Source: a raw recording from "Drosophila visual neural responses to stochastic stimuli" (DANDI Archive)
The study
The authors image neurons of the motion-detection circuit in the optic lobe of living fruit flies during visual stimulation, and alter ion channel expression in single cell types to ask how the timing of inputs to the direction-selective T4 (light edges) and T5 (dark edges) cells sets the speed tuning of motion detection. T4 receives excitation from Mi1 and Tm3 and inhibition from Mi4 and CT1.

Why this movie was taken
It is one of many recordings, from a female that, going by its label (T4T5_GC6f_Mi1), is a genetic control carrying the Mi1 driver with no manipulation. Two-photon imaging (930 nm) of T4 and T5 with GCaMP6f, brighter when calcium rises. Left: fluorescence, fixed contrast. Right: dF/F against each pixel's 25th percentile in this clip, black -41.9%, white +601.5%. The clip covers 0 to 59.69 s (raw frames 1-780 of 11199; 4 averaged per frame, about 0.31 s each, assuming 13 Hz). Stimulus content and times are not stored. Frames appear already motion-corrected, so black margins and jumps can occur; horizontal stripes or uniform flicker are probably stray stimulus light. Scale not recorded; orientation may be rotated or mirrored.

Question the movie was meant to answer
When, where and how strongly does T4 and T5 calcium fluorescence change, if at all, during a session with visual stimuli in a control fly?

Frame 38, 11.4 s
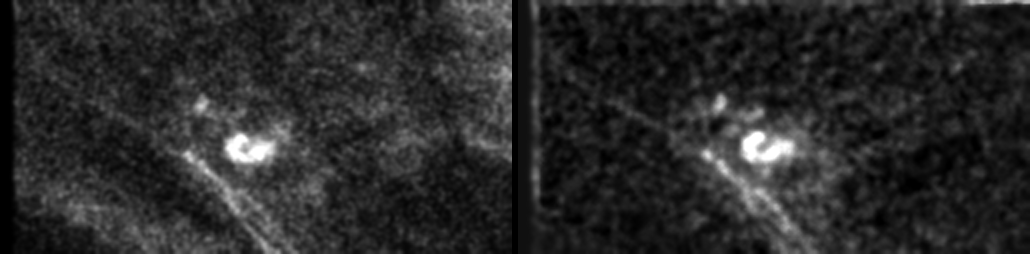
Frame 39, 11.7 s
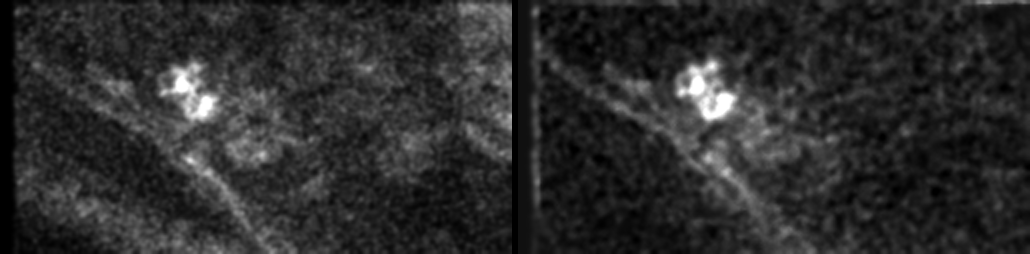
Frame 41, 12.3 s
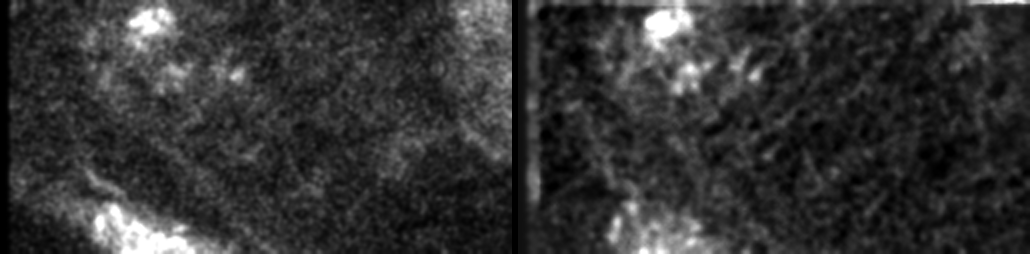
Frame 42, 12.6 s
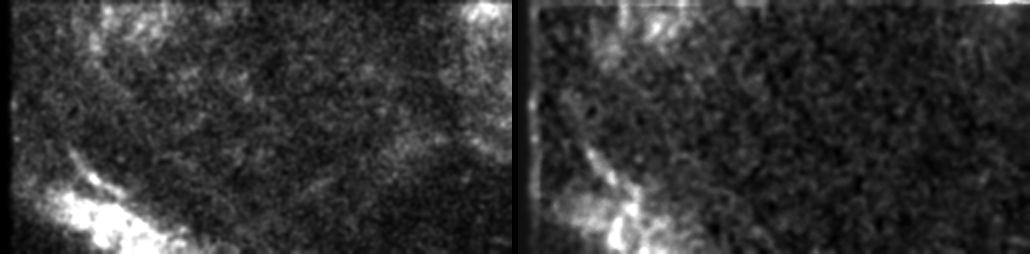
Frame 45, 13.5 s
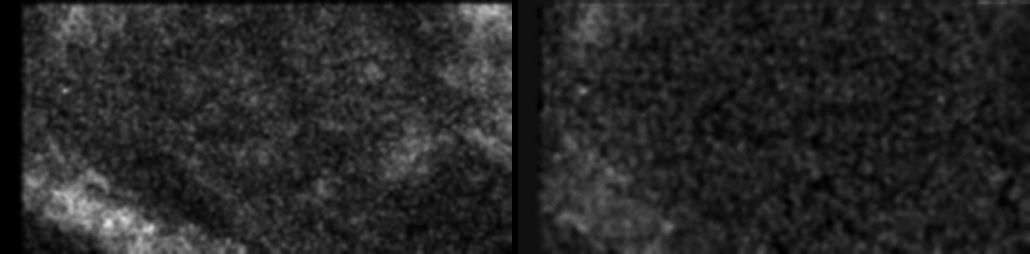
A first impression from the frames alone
Band and arbor order is mirrored between the first and third bursts. Seen: in the first burst the band lights strongly only after several arbors, at 12.3-12.6 s, just as the border arbors are reached. In the third it leads (33.5 s), just before and during the border cluster (33.8 s). In both cases the band is the temporal neighbour of the border arbors. Inference: the band's cells view the part of visual space next to that seen by the border arbors, so reversing the edge reverses the order. A dendritic layer would respond to both directions because subtypes intermingle there, whereas arbors are sorted by direction. The mirror order argues against a fixed conduction delay from dendrite to terminal in the same cells.

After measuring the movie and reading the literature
Motion-detector band and terminals mirror opposite bursts
In three of four flies that could be tested, an apparent input layer and the output endings of motion-detecting neurons lit up in one order during one burst and in the reverse order during another, as expected if both are maps of the visual scene swept by edges moving in opposite directions.

What is missing comes first: stimulus times, receptive fields and repeats are not available, so reversed edges are inferred. One of four testable flies does not mirror, and a near-zero lag holds in only one of three that do.

T4 and T5 cells have dendrites in one neuropil and terminals in the lobula plate, and these neuropils keep the map of the eye. In this control fly activity climbs the arbors in burst 1 (frames 37 to 41) and the band peaks last, at 42-43. In burst 3 the band peaks at 110-111, the top arbor at 111, and activity descends to frame 116. The observation is confirmed; the strongest arbors in the two bursts mostly differ, as expected if terminals are sorted by direction.

Many pixels respond in both bursts. Their peak times in bursts 1 and 3 correlate at -0.84 over band and arbors, and -0.83 after re-registration. If position alone sets the time, the two times add to a constant; a fixed lag shifts the sum. Here band and arbors agree within about a third of a frame.

The reversal repeats in rec_15982324, band late then early (few band pixels), and in rec_15983240, band early then late, as another plane through the two maps would give. It fails in rec_15983080 (arbors +0.31, band +0.04). Two slowpoke movies lack a clear band. In both mirrored replicates the band also leads by 0.65-1.19 frames. So visual position dominates the order, but a delay on top is not excluded; the reader's argument against a fixed delay is only partly supported.

The reader missed that the band responds in bursts 1 and 3 and hardly in 2 and 4, though arbors respond in all four, and that another set of fibres lights in 2 and 4. With the band's weak direction preference (0.16 against 0.46), this fits dendrites of one type, T4 or T5, answering one contrast. That identity is inferred.

Other findings against a simple mirror: the sweep within the band reverses only partly, an early shoulder appears at frames 107-109, and the weak band signal in burst 4 comes last.

Processing: averaging four raw frames blurs timing to 0.31 s but cannot reverse an order separated by about 0.9 s; motion correction left shifts up to 4 px in 5 of 31 frames, and removing them changed nothing. The 60 s excerpt leaves one trial per condition.

The nearest paper opened, PMC5582866, holds every ingredient; only the sequence is added. The source paper could not be opened. This is a clean but ordinary illustration of retinotopy.

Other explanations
1. Fixed dendrite-to-terminal delay alone: rejected as the cause of the order, since the sign flips in 3 flies. About 2%. As an added component it remains open: near zero in the main movie, band leading 0.2-0.37 s in 2 others. That is far longer than conduction and could be slower terminal calcium, out-of-focus signal, or unequal preferred- and null-direction timing.
2. Band is another cell class or other label with its own visual response: about 10%; identity rests on position, fibres and tuning.
3. The two bursts are not simple reversals (other axis or stimulus): about 6% for the main movie, whose four bursts pair cleanly by order; a live option for rec_15983080.
4. Motion, stray light, focus: under 2%; registration leaves the result unchanged.

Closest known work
PMC5582866 (opened, passages), the nearest: T4 dendrites in proximal medulla, T5 in lobula, four subtypes per column, retinotopic neuropils, terminals sorted by direction (selectivity about 0.8), ON and OFF edges. Same: every ingredient. Different: the passages read show no dendrite-versus-terminal sequence under reversed motion. Left as new: only that sequence, as a demonstration.
PMC7069908 (opened, passages): T4 answers ON, T5 OFF edges; layers by direction. Different: review, no such timing.
PMC12488493 (opened, passages): columnar retinotopy to T4 dendrites in M10, terminals in lobula plate layers. Different: anatomy and H2 recordings.
PMC5047565 (opened, passages): calcium imaging of T4/T5 terminals. Different: gratings, terminals only, no sequence.
PMC4978522 (abstract only): single-column stimulation, T4 direction mechanism.

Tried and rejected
Loose masks gave noisy slopes; replaced by a noise cut. rec_15983080 tested with wider windows and with its two arbor columns apart: 0.09 and 0.45, still no reversal. Band strips in the two slowpoke movies were not clearly a band. Near-zero lag as a general result: rejected, it fails in two flies. Burst pairing by order is clean in the main movie, weaker in rec_15983240 and rec_15982324, and absent in rec_15983080, where 1-2 is 0.21 and 3-4 -0.05.

